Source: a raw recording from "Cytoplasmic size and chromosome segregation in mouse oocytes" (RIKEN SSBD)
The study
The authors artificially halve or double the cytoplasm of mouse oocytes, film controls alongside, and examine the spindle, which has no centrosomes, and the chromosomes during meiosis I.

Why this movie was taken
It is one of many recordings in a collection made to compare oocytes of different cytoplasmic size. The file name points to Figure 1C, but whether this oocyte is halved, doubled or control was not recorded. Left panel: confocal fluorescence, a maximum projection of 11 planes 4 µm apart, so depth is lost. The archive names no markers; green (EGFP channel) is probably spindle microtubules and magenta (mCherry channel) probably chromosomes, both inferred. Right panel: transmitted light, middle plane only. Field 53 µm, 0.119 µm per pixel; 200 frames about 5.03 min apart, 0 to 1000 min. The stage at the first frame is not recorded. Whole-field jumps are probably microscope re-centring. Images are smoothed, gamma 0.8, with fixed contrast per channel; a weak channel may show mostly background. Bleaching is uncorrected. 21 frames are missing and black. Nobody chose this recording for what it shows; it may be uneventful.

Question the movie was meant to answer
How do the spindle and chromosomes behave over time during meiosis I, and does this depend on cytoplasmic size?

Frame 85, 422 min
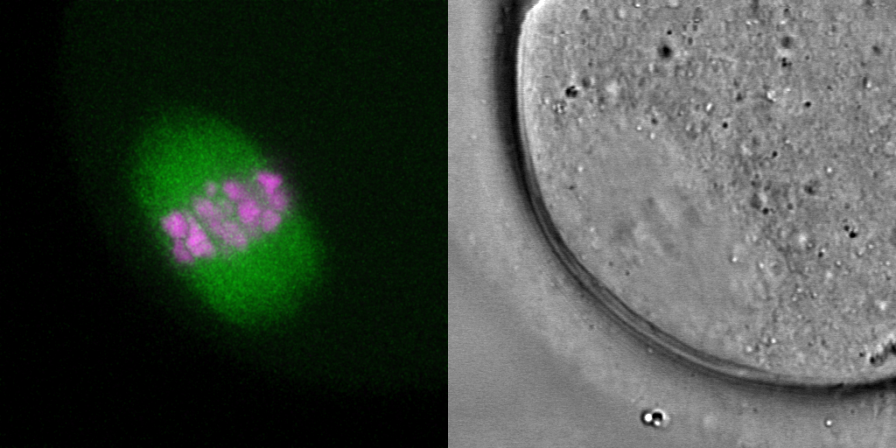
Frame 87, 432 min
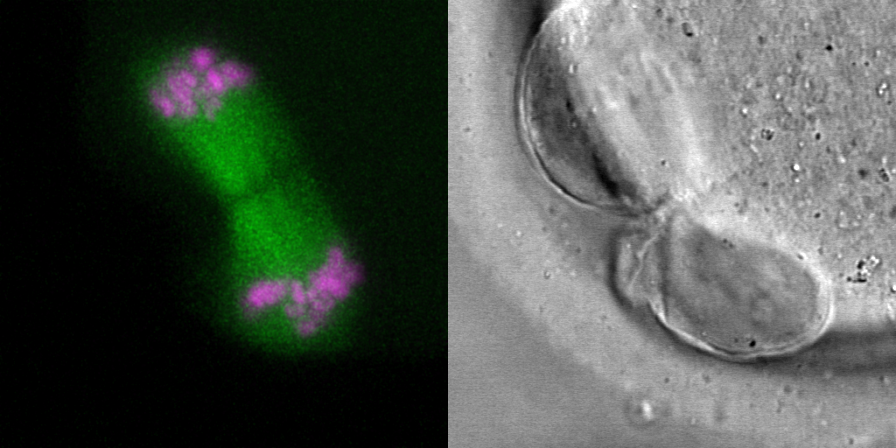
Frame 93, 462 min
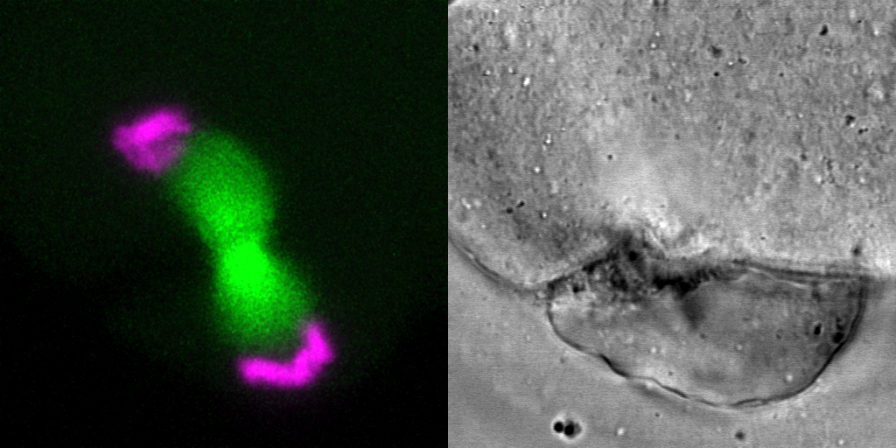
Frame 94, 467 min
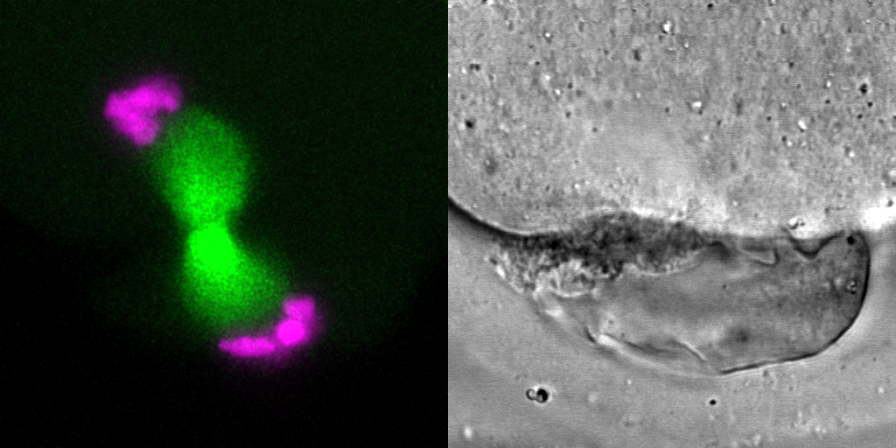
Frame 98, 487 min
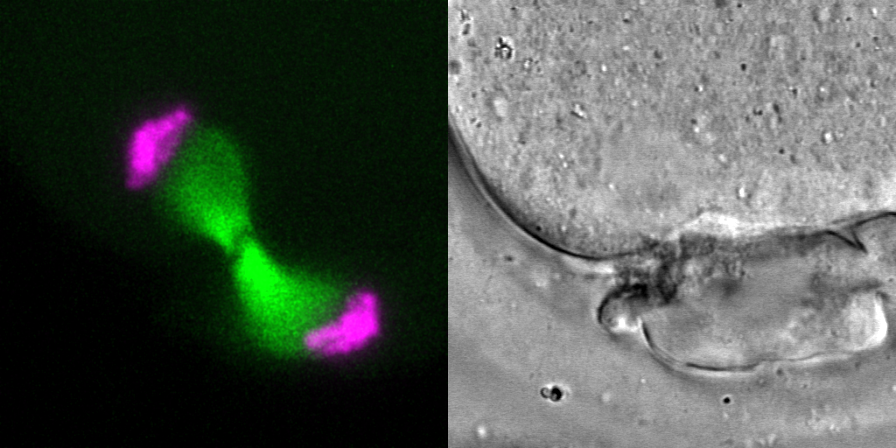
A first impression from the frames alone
Two large cortical bulges in meiosis I, one of which is reabsorbed as the spindle turns from parallel to steep. With the spindle nearly parallel to the cortex, one bulge grows beside each chromosome set (432–457 min). By 462 min the egg-side bulge has merged into granular cytoplasm and the other is the polar body. Established: two protrusions that resolve into one are described in activated meiosis II eggs. Here it happens in meiosis I, so asymmetry is decided during cytokinesis and not by prior spindle migration. What picks the losing bulge is unknown; a small difference in distance to the cortex or in cortical tension is a guess.

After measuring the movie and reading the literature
Two bulges form, but only one polar body
In three of four mouse eggs examined, splitting off the first polar body began with two surface bulges over a flat-lying spindle and ended with one polar body, a sequence already known from the egg's second division.

Mouse eggs discard half their homologous chromosomes into a small first polar body, usually pictured as one protrusion pushed out by a spindle pole. In three of the four central oocytes I examined the division looked different: two bulges over a flat-lying anaphase spindle, ending in one polar body. The fourth was ambiguous.

What could not be tested comes first. There are no z stacks, so angles are projected. No cortical marker or perturbation tests the cause, and cytoplasmic size is unrecorded. The collapse falls on missing frames in both repeat oocytes.

In the main oocyte the spindle lies 1-17° from the surface from frame 86 to 92. A bulge appears beside each chromosome set, with a one-sided cleft at the midzone. The bulges reach similar sections (387 and 389 µm²), and at frame 90 both sets sit about 9 µm outside the base line, inside their bulges. The upper set then withdraws, to 3 µm outside at frame 92 and 17 µm inside at frame 93, as its bulge vanishes; the angle becomes 54-62°. In the image the spindle keeps its direction; the egg surface swings about it. One repeat oocyte shows both sets entering bulges; in the other the losing set stayed inside throughout.

Could projection or the single plane create this? Transmitted light alone could lose a bulge by refocusing. The green cytoplasm, projected over 11 planes, shows two lobes before and one after, and chromosome separation is steady across the loss. A lobe hidden above or below, moderate tilt, or partial fusion remain possible. An automatic angle fit disagreed (12-22° after the turn) but its radius was unstable, so the final angle rests on hand-drawn lines, and part of the sudden jump reflects the base line changing from two bulges to one.

The best explanation is the meiosis II sequence: two protrusions, midzone furrow, inward movement of one set and collapse of its protrusion (PMC8448345). The mechanism is inferred. In meiosis I, flat cortical spindles, early one-sided furrows and asymmetric outcomes are published, and a parallel-then-rotating claim is cited as disputed (PMC6168559). The explicit loss of one of two bulges in meiosis I is all that might be new, within the open literature searched.

The claim that asymmetry is decided only in cytokinesis is not supported: the spindle is already at the edge. Which set leaves may be settled late. A nearness bias is suggested in two cells, but sets are level at other frames. The source abstract says nothing on this; the paper itself was unavailable.

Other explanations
1. The second bulge only left the imaged plane. For: transmitted light is one plane and the view changes sharply between 92 and 93. Against: the 11-plane green outline has no second lobe afterwards, and the upper set begins to withdraw one frame before the loss (-9.0 to -3.1 µm, frames 90-92). A lobe directly above or below the egg would be hidden by projection. About 8%.
2. The spindle was already steep in depth before anaphase. For: angles are projected. Against: two bulges in the image plane, one beside each set, sets 16-35 µm apart in projection, and separation almost constant at the transition. A moderate tilt is not excluded. About 7% for a steep one.
3. The bulges fused into one polar body. For: polar-body section grows from 462 to 519-564 µm² and debris marks the cleft. Against: fusion of two sections of about 450 µm² should give more, and the upper outline joins the egg. Sections are not volumes, so partial transfer is possible. About 8%.
4. Manipulation, culture or neighbour contact makes spindles lie flat. Untestable; it affects generality, not the reality of the bulges. The two repeat oocytes touch neighbours; the main one shows none in view.

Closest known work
Nearest: PMC8448345 (opened), mouse meiosis II: two protrusions above two DNA clusters, midzone furrow, rotation, collapse of the protrusion over the internalised cluster; the extruded cluster tends to be nearer the cortex beforehand (76.4%). Same sequence; differs in division and in having molecular tests and 3D tracking.
Nearest in meiosis I: PMC6168559 (opened): most spindles perpendicular; cortical non-perpendicular spindles furrow early on the near side and divide asymmetrically if one pole becomes anchored (n=13), near-symmetrically if neither pole protrudes. It cites disputed earlier work (not opened) on a parallel meiosis I spindle that rotates 90°, akin to meiosis II. Same: flat spindle, one-sided furrow, asymmetric outcome. Differs: no paired bulges with one lost in the passages read.
PMC3179692 (opened): meiosis II cap protrusion, one-sided furrow, myosin-dependent rotation.
PMC3690527 (opened): Cdc42/N-WASP in both meiosis II protrusions; meiosis I cap over segregated homologues.
PMC7341875 (opened), PMC3256179 (opened): no two-bulge sequence in passages read.
Left as new: at most, an explicit meiosis I example of two bulges, both entered by chromosomes in projection, with one lost.

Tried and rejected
Automatic circle-fit angle: fitted radius varied from 24 to 42 µm and bulges biased it. It gave only 12-22° in frames 93-96 and 36° in 92, which disagrees with the hand-drawn base lines; I judge the fit wrong because the base of the polar body is plainly near horizontal in checks, but the final angle rests on hand-drawn lines. Frame 85 clustering followed the metaphase plate and is discarded. Elongation traces were contaminated by neighbours in 3_19_L25, so stages there were read by eye. Size of bulge as predictor: the loser was smaller at first (192 against 279 µm²) but equal by frame 90; one cell, no claim. Size class: unrecorded.

